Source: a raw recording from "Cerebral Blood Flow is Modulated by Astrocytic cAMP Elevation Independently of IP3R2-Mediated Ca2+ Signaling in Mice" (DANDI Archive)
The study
Astrocytes wrap the brain's blood vessels. The authors ask whether raising astrocyte cAMP changes vessel diameter, and whether this needs calcium release through IP3R2. AAV delivers bPAC, a bacterial enzyme that makes cAMP under blue light, to mouse cortical astrocytes. Astrocyte cAMP, astrocyte calcium or labelled plasma is imaged; control mice, IP3R2 knockouts, startle and whisker stimulation serve as comparisons.

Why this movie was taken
One of several recordings of astrocyte calcium around a blue-light pulse, in bPAC and control mice. This is a bPAC mouse (C57BL/6J male, about 10 weeks, ketamine-xylazine), somatosensory cortex from above, one-photon macroscope. Left: fluorescence of a red astrocytic calcium indicator, brighter as calcium rises; vessels dark, single cells not resolved. Right: smoothed change from the first 14 s (mid-grey none, white brighter, black dimmer; linear, ±72.7%). Blue light 14.2-15.2 s; the even flash then is light leak. Clip 0-89.4 s, an excerpt (raw frames 255-704 of 1600, 5 Hz), 3 frames averaged, about 0.6 s per frame. Blood volume, movement and bleaching also change brightness; motion and bleaching uncorrected. Scale unrecorded; view may be rotated or mirrored.

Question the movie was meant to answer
Does astrocyte calcium fluorescence change after the blue-light pulse in a bPAC mouse and, if so, when, where and in which direction?

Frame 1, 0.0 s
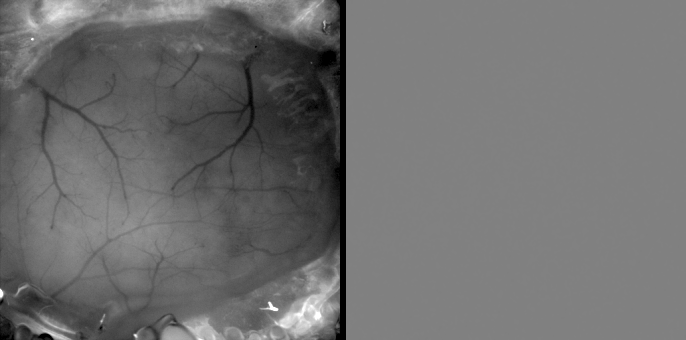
Astrocytes in this patch of somatosensory cortex tile the tissue with fine processes that contact synapses and endfeet that wrap the blood vessels, so they are placed to link neural activity to blood flow. Their best-known calcium source is the endoplasmic reticulum: Gq-coupled receptors generate IP3, which opens IP3R2. The cAMP pathway normally runs separately, through Gs receptors and adenylyl cyclase. Here bPAC lets a second of blue light make cAMP inside the astrocytes directly, testing whether cAMP alone can alter their calcium.

The astrocytes are now at rest, before the pulse. Their pooled indicator signal forms a diffuse glow across the exposed cortex, and the change map is uniformly mid-grey, so no region stands out from its own baseline average. Ketamine-xylazine probably helps keep them quiet, since xylazine suppresses noradrenaline release, a strong driver of astrocyte calcium in other work. The glow is uneven, strongest around the branching vessels in the close-up, which probably reflects viral expression and illumination more than resting calcium. Haemoglobin absorbs light, so surface vessels appear as dark trees; the darker, thicker ones are probably veins and the paler ones arteries, though flow is not visible. Some branches end abruptly, probably where they dive into or emerge from the cortex.

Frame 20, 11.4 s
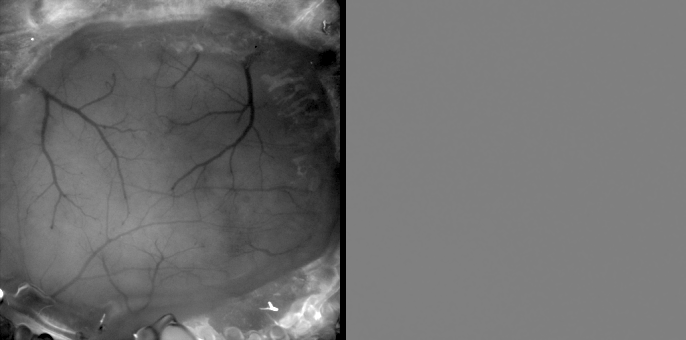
The astrocytes stay quiet for these 11 seconds: the change map remains mid-grey across the whole cortex, and no wave or local patch of calcium rises above the baseline average. That rules out a large, synchronised calcium event such as arousal can trigger in awake mice, but not small, brief signals in single fine processes or endfeet, which would average out in this pooled glow.

The surface vessels also keep their course and show no obvious change in width, so the tissue appears steady in blood supply and position. Neither bleaching nor drifting blood volume has produced a visible trend. If bPAC makes some cAMP in the dark, as it does slightly in other work, it is not driving a visible calcium change here. A sizeable shift after the pulse would therefore stand out from a flat baseline, though timing alone would not prove that cAMP caused it.

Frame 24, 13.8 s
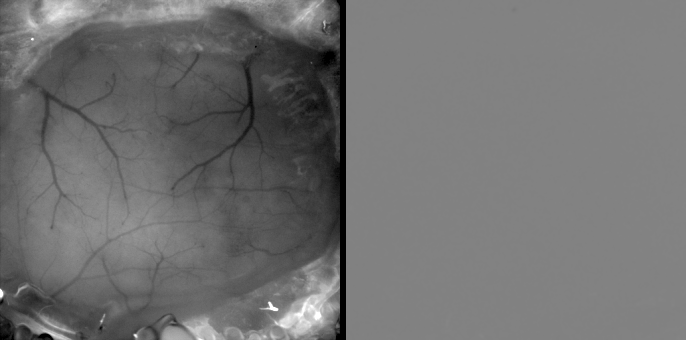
The astrocytes show no calcium response yet. They stay at baseline until the last frame, where the change map lightens very slightly and evenly. That frame averages roughly 13.8 to 14.4 s, so it probably catches the start of the blue pulse; the lift extends equally over cortex, vessels and the tissue beyond the exposed area, as light leak would and a signal from astrocytes would not.

Within the cells, bPAC has probably just begun absorbing blue light and converting ATP to cAMP, but the movie cannot show this because the indicator reports calcium. Any calcium effect needs further steps, such as cAMP acting through PKA or Epac on release channels or pumps, and in other work such coupling takes seconds or longer. The surface vessels keep their course and apparent width, so blood supply has not visibly changed either. The real test begins once the light is off.

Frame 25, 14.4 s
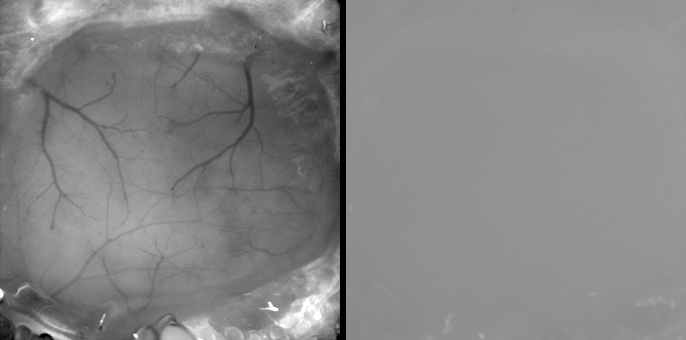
The astrocytes are now within the blue pulse, so bPAC is probably converting their ATP into cAMP, but nothing here shows calcium responding yet. The change map has lightened by about 10–13% in a single step, almost evenly. The bone margin lightens about as much as the cortex, and the strongest spots lie in non-neural material outside it. Astrocyte calcium would not produce that pattern, so it fits leaked blue light, and a small calcium change beneath it would be hidden.

The surface vessels keep their course and show no clear change in width. They look slightly paler, probably because added light fills in their dark lumens, so this should not be read as a loss of blood. In other work bPAC goes on making cAMP after a half-second flash, its activity decaying with a time constant of about 10 s (PMC8522238), so cAMP could keep building once the leak has gone and calcium can be judged again.

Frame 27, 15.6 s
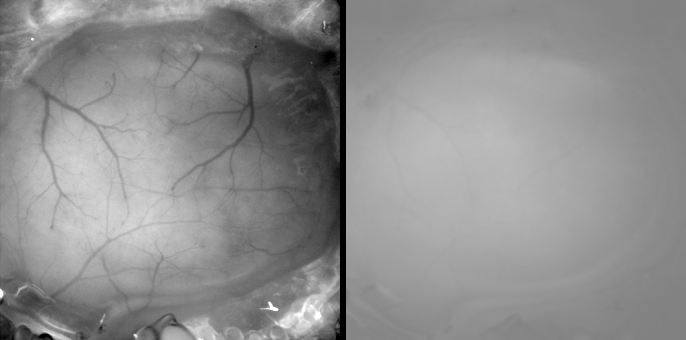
The astrocytes now raise their calcium together across most of the exposed cortex. A faint central lift appears as the pulse ends, and in the next frame, after the light is off, it grows to roughly 30% above baseline. Meanwhile the bone margin stays at about 1–7%, and the larger vessels stand out as lines of smaller change, as expected if the signal comes from tissue around the blood. Leaked light explains neither this pattern nor growth in the dark.

Calcium thus begins rising about a second after light onset, at the fast end of the delay suggested earlier. Near-simultaneous onset suggests that many cells are driven at once rather than a wave passing between them. Newly made cAMP probably promotes store release, but IP3R2's role is untested here. In other work PKA potentiates IP3R2, while cAMP alone does not open IP3 receptors but makes them more sensitive to IP3 and calcium (PMC5471599), so some resting IP3 would be needed on that route. Light-evoked arousal or blue-light photoswitching of the red indicator could contribute, but one control mouse given the same pulse shows the flash and no rise after it, which weighs against both. The vessels show no clear change in width, making altered blood volume an unlikely main cause.

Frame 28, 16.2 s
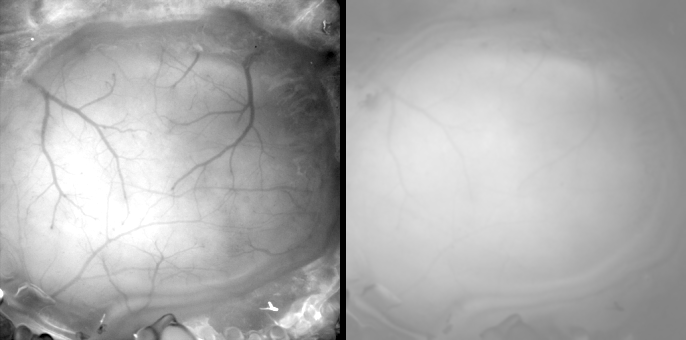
The astrocytes' calcium rise is steep and still gaining pace: within 0.6 s the increase nearly doubles, to about 50–60% above baseline over the central cortex, and most of the exposed surface climbs together with no discrete travelling front. The gain is smaller toward the cortical edge, at roughly 20% along the outer cortex, and along the large vessels. The lower bone rises only about 3%, but the bone beside the upper cortical margin rises about 16%, probably from fluorescence scattered out of the neighbouring tissue.

Growth a second after the light ended suggests that something made during the pulse is still acting. Lingering cAMP is the likely candidate, and a rise this fast probably includes regenerative store release, in which calcium helps open more release channels; which channels is not shown. Direct photoswitching of the indicator would be expected to peak with the light and then fade; in the related sensor R-GECO1 the photoactivated state halves in under a second (PMC3586699), so it now looks unlikely as the main cause. A light-evoked arousal response would be expected in a control mouse too, and the one examined shows none. Vessel widths show no clear change, so any vascular response has yet to appear.

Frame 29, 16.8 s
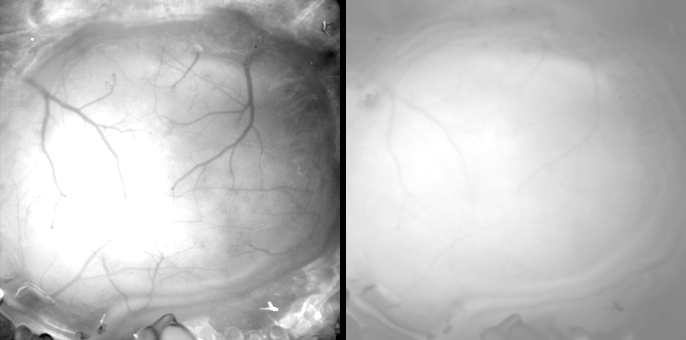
The astrocytes' calcium is still rising across the exposed cortex, but more slowly in the middle. The central increase goes from about 50–60% to 62–72% above baseline, roughly half the step before. The brightest patches have just reached the map's 72.7% ceiling, so their true level could be higher, but cortex below that limit also gains less. Slowing would fit calcium release beginning to be balanced by pumps returning calcium to the stores and exporting it, or by partly emptied stores; indicator saturation could add to it.

The whole field still climbs, with lower values toward the cortical margin. The margin is now catching up: in this step it adds nearly half to its own increase, while the middle adds about a quarter. The response is therefore graded in time as well as size, probably because cells at the edge received less light or carry less bPAC and reach threshold later, although a quick spread between cells within less than a second cannot be excluded. There is no sharp advancing edge, so drive common to many cells remains the simpler reading. Fine vessels vanish in the brightest tissue because the display clips, which says nothing about constriction. The larger vessels keep their course, but the glare makes small width changes unreadable there.

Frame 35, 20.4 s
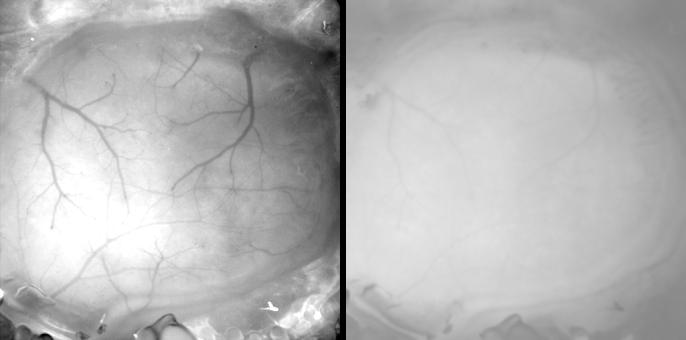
The astrocytes' calcium peaks and begins to fall, but not everywhere at once. The middle of the cortex tops out at about 17.4–18.0 s, roughly three seconds after light onset, whereas the outer cortex goes on rising to about 18.6 s, when the middle is already falling. The response therefore reaches the margin late as well as weakly, as expected if cells there make less cAMP or have less bPAC. The middle peaks near 66% above baseline; the true height is hidden only in and beside the close-up, where up to about an eighth of the map exceeds its 72.7% ceiling. By 20.4 s, fluorescence is down to about 45–53% there, declining more slowly than it rose, with no sharp retreating edge.

Pumps are probably now clearing calcium into the stores and out of the cells faster than channels release it; partly emptied or inactivated release sites would help, and indicator unbinding may slow the apparent fall. Since bPAC activity outlasts its light pulse in other work, cAMP is probably still high, suggesting that calcium does not simply track cAMP. Extra blood absorbing light could also contribute to the dimming, but the large vessels show no clear widening; fine branches reappear because glare has receded, not because they have dilated.

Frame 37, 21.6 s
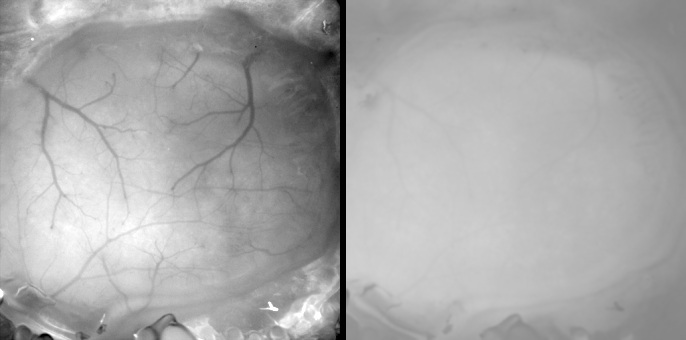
The astrocytes are still lowering their calcium together: over 1.2 s the central signal falls from about 50% to roughly 40% above baseline. The decline is steady and field-wide, with no patch clearly holding its calcium up and no receding front, so each cell is probably clearing its own calcium, through SERCA pumps into the stores and plasma-membrane pumps and exchangers outward. Release has evidently dropped below the rate of removal, but the cells remain well above rest, so some release or entry may continue.

The large vessels fade as lines in the change map because the tissue's gain is shrinking toward theirs. Dilating vessels would tend to darken along their edges instead, and the raw view shows no clear change in width. This weakens widening of the large surface vessels as the cause of the dimming, though a diffuse rise in capillary blood could still contribute.

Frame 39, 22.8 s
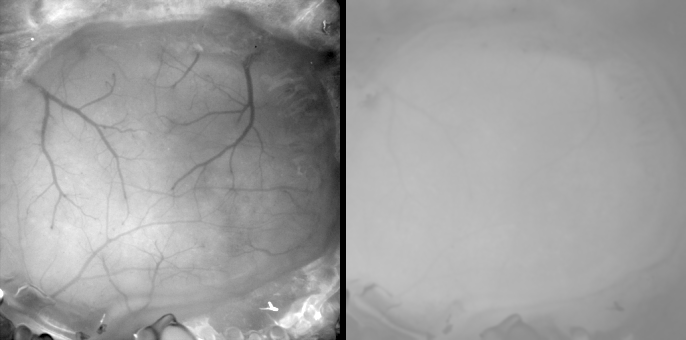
The astrocytes keep clearing calcium across the whole exposed cortex, and the central signal drops from about 40% to roughly 30% above baseline in 1.2 s. The fall is already smaller than the one before, about 8 points against 11, but each is close to a fifth of what remained. Recovery is therefore slowing in proportion to the excess, as it would if the pumps removed a fixed fraction of the extra calcium each second, with a half-time of about 3.5 s. Release that is still winding down could shape the same curve, and so could the indicator's slow unbinding and nonlinear response.

The dimming remains smooth, with no patch reigniting and no second wave, so any cAMP still present is not visibly sustaining calcium at its peak level. The surface arteries and veins keep their course, and in the close-up their widths show no clear change. A diffuse increase in capillary blood could still add to the dimming. Whether calcium stops at its old resting level is not yet known.

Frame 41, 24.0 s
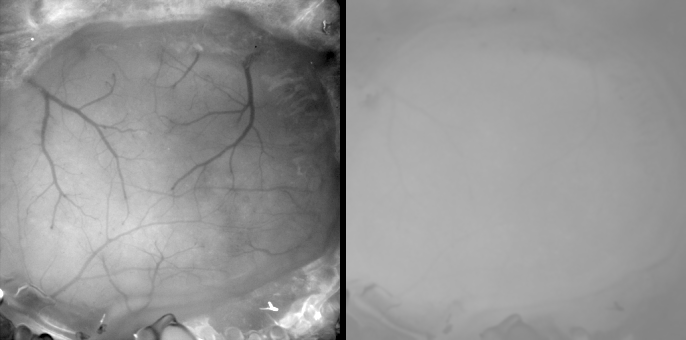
The astrocytes have now shed roughly two-thirds of their calcium signal within about six seconds of the peak: the central increase falls from about 30% to 23–27% above baseline. This step is smaller again, about 5–6 points, yet still close to a fifth of the remaining excess. That is what pumps do when they have less extra calcium to remove, and the half-time stays near 4 s.

Centre and periphery are converging as the whole cortex dims, and no region re-brightens. The event so far therefore looks like a single shared transient rather than repeated oscillations or a sustained plateau. If cAMP is still raised, the release machinery is probably no longer responding to it as strongly, through store depletion or channel inactivation, though cAMP may also be falling as phosphodiesterases degrade it; the movie cannot separate these. The surface vessels show no clear change in width, and the cells have not yet reached rest.

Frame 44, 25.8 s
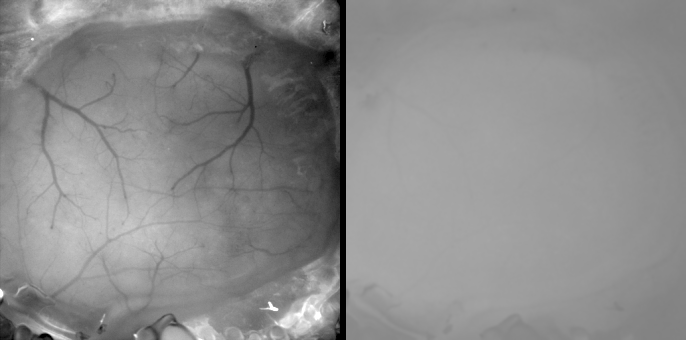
The astrocytes are still moving toward rest, but recovery is now slowing beyond what a constant clearance rate predicts: the central increase falls from 23–27% to 18–21% above baseline over 1.8 s, so the half-time has lengthened from about 3.5–4 s to more than 5 s. Had the earlier rate held, about 17–20% would remain, so the departure is small but real. Pumping by SERCA and plasma-membrane transport probably still dominates, while a weak remaining release or entry begins to hold the signal up; the indicator's nonlinearity also shapes the curve.

The decline stays smooth and shared across the exposed cortex, with no region reigniting, so the cells show no oscillation. The surface vessels show no clear change in width in the close-up. Calcium has not yet returned to baseline, and whether it will settle there or undershoot remains open.

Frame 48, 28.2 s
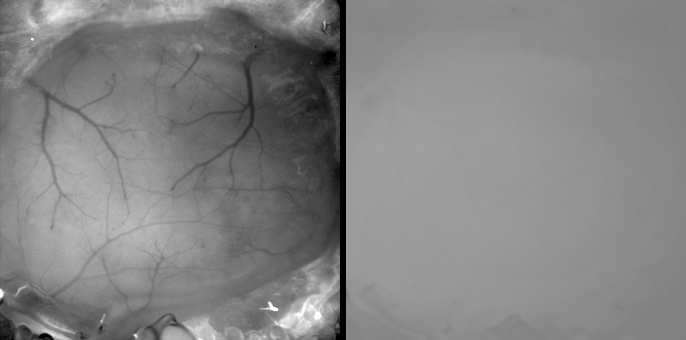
The astrocytes continue to lower their calcium but are leaving the fast phase of recovery: the central increase slips from 18–21% to about 14–17% above baseline over 2.4 s. The half-time has stretched to roughly 7–10 s, about twice or more that of the fall just after the peak. Clearance no longer simply follows the remaining excess, so something is now holding up the tail, probably a small lingering leak from the stores or the calcium entry that refills them.

The dimming stays smooth and shared. The cortical margin farthest from the close-up is nearest to baseline, at about 6%, while the more strongly fluorescent cortex keeps more signal. Its peak cannot be compared because the map clipped, so this need not mean slower clearance there. No patch reignites, so any cAMP still present is not triggering a second visible release. The surface vessels show no clear change in width, though capillary blood volume remains unresolved.

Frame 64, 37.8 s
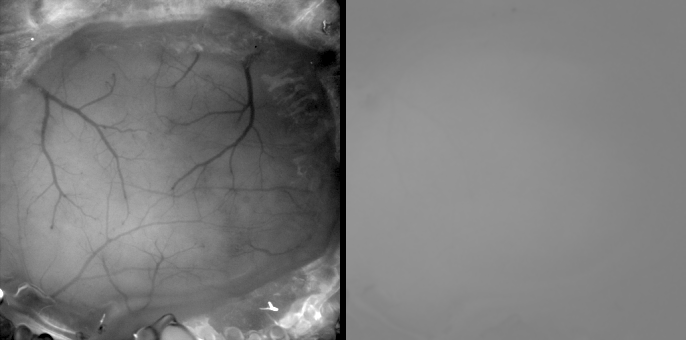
The astrocytes have entered a much slower phase of recovery: over 9.6 s the central signal falls only from 14–17% to 10–13% above baseline, and by about 35 s it is almost level. At the half-time of the first fall only about 2–3% would be left, so fast clearance has given way to a small, persistent elevation.

Slow release or store-refilling entry, perhaps supported by lingering cAMP, is probably offsetting the pumps. Lasting blue-light activation of the red indicator is a less likely source, because a control mouse given the same pulse keeps no such residue. Slightly less blood absorbing light could still contribute, so the tail alone does not prove raised calcium.

The cortex around and beside the close-up retains most of the excess, while the opposite margin is almost at baseline. No patch reignites and nothing undershoots. The surface vessels keep their course and show no clear change in width, although changes below this resolution remain possible.

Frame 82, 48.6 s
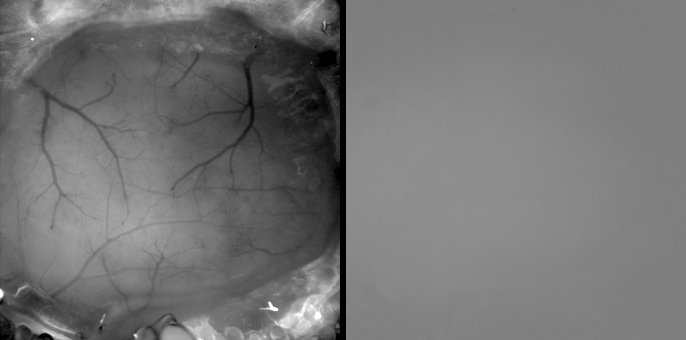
The astrocytes' pooled signal leaves its near-plateau and falls again: over nearly 11 seconds the residual excess slips from 10–13% to 7–8% above baseline in the middle and close-up, and the fall is getting faster, from about 0.2 to 0.4–0.5 percentage points per second. Pumps removing a shrinking excess would slow down instead, so a second process has probably begun. The driver holding up calcium may be failing, for example as phosphodiesterases degrade cAMP, or extra blood in the tissue may be absorbing more light. The slow drop of a control mouse, under 0.1 point per second, is too small to account for it.

The upper cortical margin loses most for its size, from about 7% to 2%, and the bone edge beside it is now just under baseline. The strongest residue still lies across the close-up and the middle of the cortex. The surface-vessel widths show no clear change, so no visible dilation accompanies the new decline. No rebound or second wave appears.

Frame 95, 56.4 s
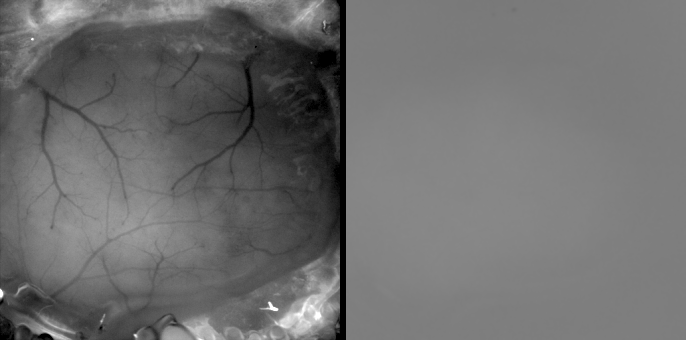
The astrocytes lose about half of their remaining signal, bringing the close-up and central cortex from 7–8% to about 3.5–4% above baseline in 7.8 s. The fall keeps steepening, past 0.5 percentage points per second. The plateau-like tail was therefore temporary: whatever sustained it may be fading, perhaps as phosphodiesterases remove the last cAMP. A fall that gathers speed also fits more blood spreading through the tissue, and steady bleaching does not explain it.

The upper cortical margin has already crossed its pre-pulse level, to about 2% below it, with the adjoining bone edge about 3% below. The pooled signal is thus dipping under baseline at one edge while the middle is still raised. A calcium undershoot could do this, but bone contains none of the labelled cells, so its dimming probably reflects scattered light from cortex or a change in absorption. The remaining excess forms a broad band across the close-up and the middle of the cortex. The surface vessels show no clear change in width, so visible dilation does not explain the dimming, although capillary blood remains unresolved.

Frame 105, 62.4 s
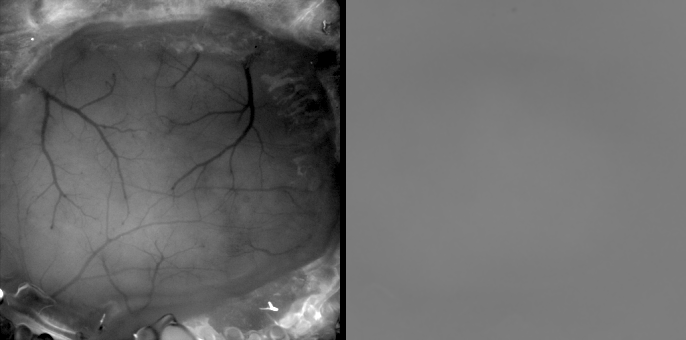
The astrocytes' pooled signal crosses its pre-pulse level in the middle of the cortex: within 6 s it falls from 3–4% to roughly 0.5% above baseline there and to about 1% below in the close-up, some 47 seconds after the pulse ended. The decline is near its fastest, at about 0.5–0.7 percentage points per second, so the signal is not easing into rest but passing through it.

The cortical margin nearest the upper bone edge is now about 5% below baseline, and the bone beside it about 4%. A true calcium undershoot is possible, if pumps or refilling stores overshoot rest. More blood in the tissue is at least as likely, since in other work blue light alone can raise flow under ketamine-xylazine (cited in PMC10487464) and absorption by blood dims widefield fluorescence (PMC12119086). Bleaching is too slow and steady to do this by itself. The centre's apparent return therefore cannot be taken as calcium settling exactly at rest. No second wave appears, and the surface vessels show no clear change in width.

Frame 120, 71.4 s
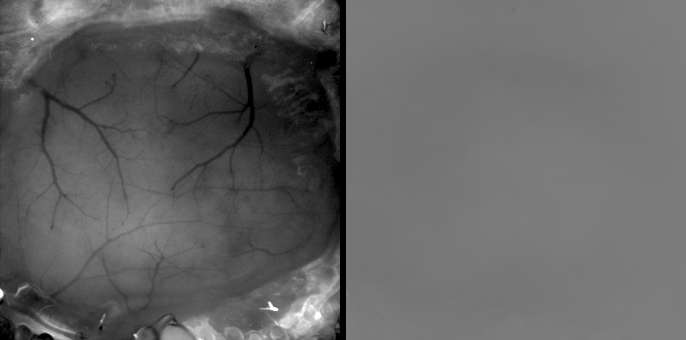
The astrocytes' pooled signal is now below its pre-pulse level almost everywhere: over 9 s the middle of the cortex goes from about baseline to 3% below, and the close-up from about 1% to 6% below. The change is smooth, with no second wave, so the cells have shown only the single transient.

The dip has spread from the upper margin into the close-up, while the margin itself, at about 7% below, has nearly stopped falling. A dip that moves through regions at different times and then levels off is not what steady bleaching gives. It could be a calcium undershoot, if pumps stay more active than at rest or refilling stores hold cytosolic calcium down, or a rise in capillary and small-vessel blood that fills one territory after another. The bone outside the cortex is 2–5% below, so some of the loss is not from astrocytes at all. The exact resting level cannot be judged from this map. The larger vessels look blacker because the display's dark limit clips their lumens; their widths show no clear change, so their dilation is not a visible cause.

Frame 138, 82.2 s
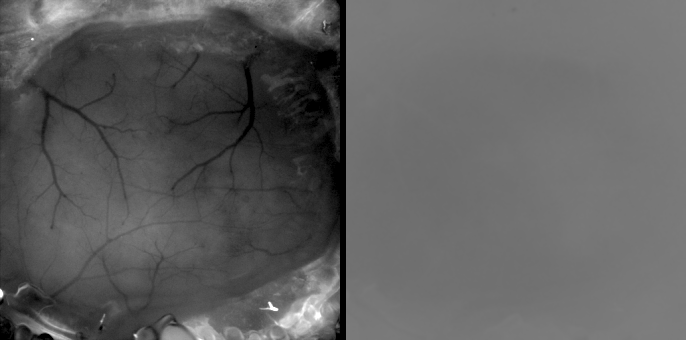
The astrocytes stay quiet, with no second transient, while their pooled signal keeps sinking below its pre-pulse level. Over nearly 11 s the close-up slips from about 6% to 10% under baseline and the middle of the cortex from 3% to 7%, and the far side, at about 5% below, remains closest to baseline. The dark upper margin now stands out less because it has levelled off near 8% and neighbouring cortex has dimmed to match it or pass it.

The area now lowest was among the last to lose its excess, so it has moved from lingering elevation to deficit. A calcium undershoot could do this if pumps remain stimulated or stores take up extra calcium. Bleaching and slow drift probably contribute: a control mouse, which has no calcium response, is 5–6% down at its centre by this time. Here the loss is larger, and it arrived late and then levelled at the upper margin, so something more than bleaching is likely. Extra capillary blood would fit, but surface-vessel widths show no clear change.

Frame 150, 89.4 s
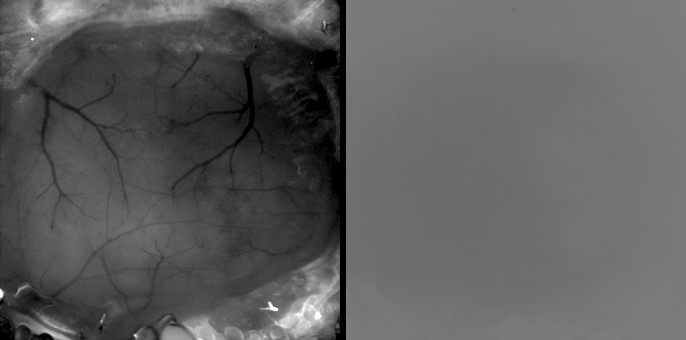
The astrocytes finish the clip without a second calcium transient, while their pooled signal sinks a little further, to about 12% below its pre-pulse level in the close-up and 10% in the middle of the cortex. The far side is 6–7% below. The close-up is now levelling off, as the upper margin did before it, while the middle still falls. Bone is also below baseline, by about 2–5%. A control mouse ends about 6% down, so bleaching and drift could supply around half of the deepest deficit.

Surface vessels now stand out faintly as paler lines, so the tissue beside them has lost about half a percentage point more than they have. That fits fading tissue fluorescence, from bleaching or lower calcium, better than dilation of those vessels, which would darken their edges; widths show no clear change. Diffuse capillary blood remains possible.

In this mouse, then, fluorescence rose across the cortex just after the pulse, peaked about three seconds after light onset, recovered over tens of seconds and ended below where it began. A cAMP-triggered calcium release explains the rise well, and a control mouse without it supports bPAC's part, but only the knockouts can test IP3R2.

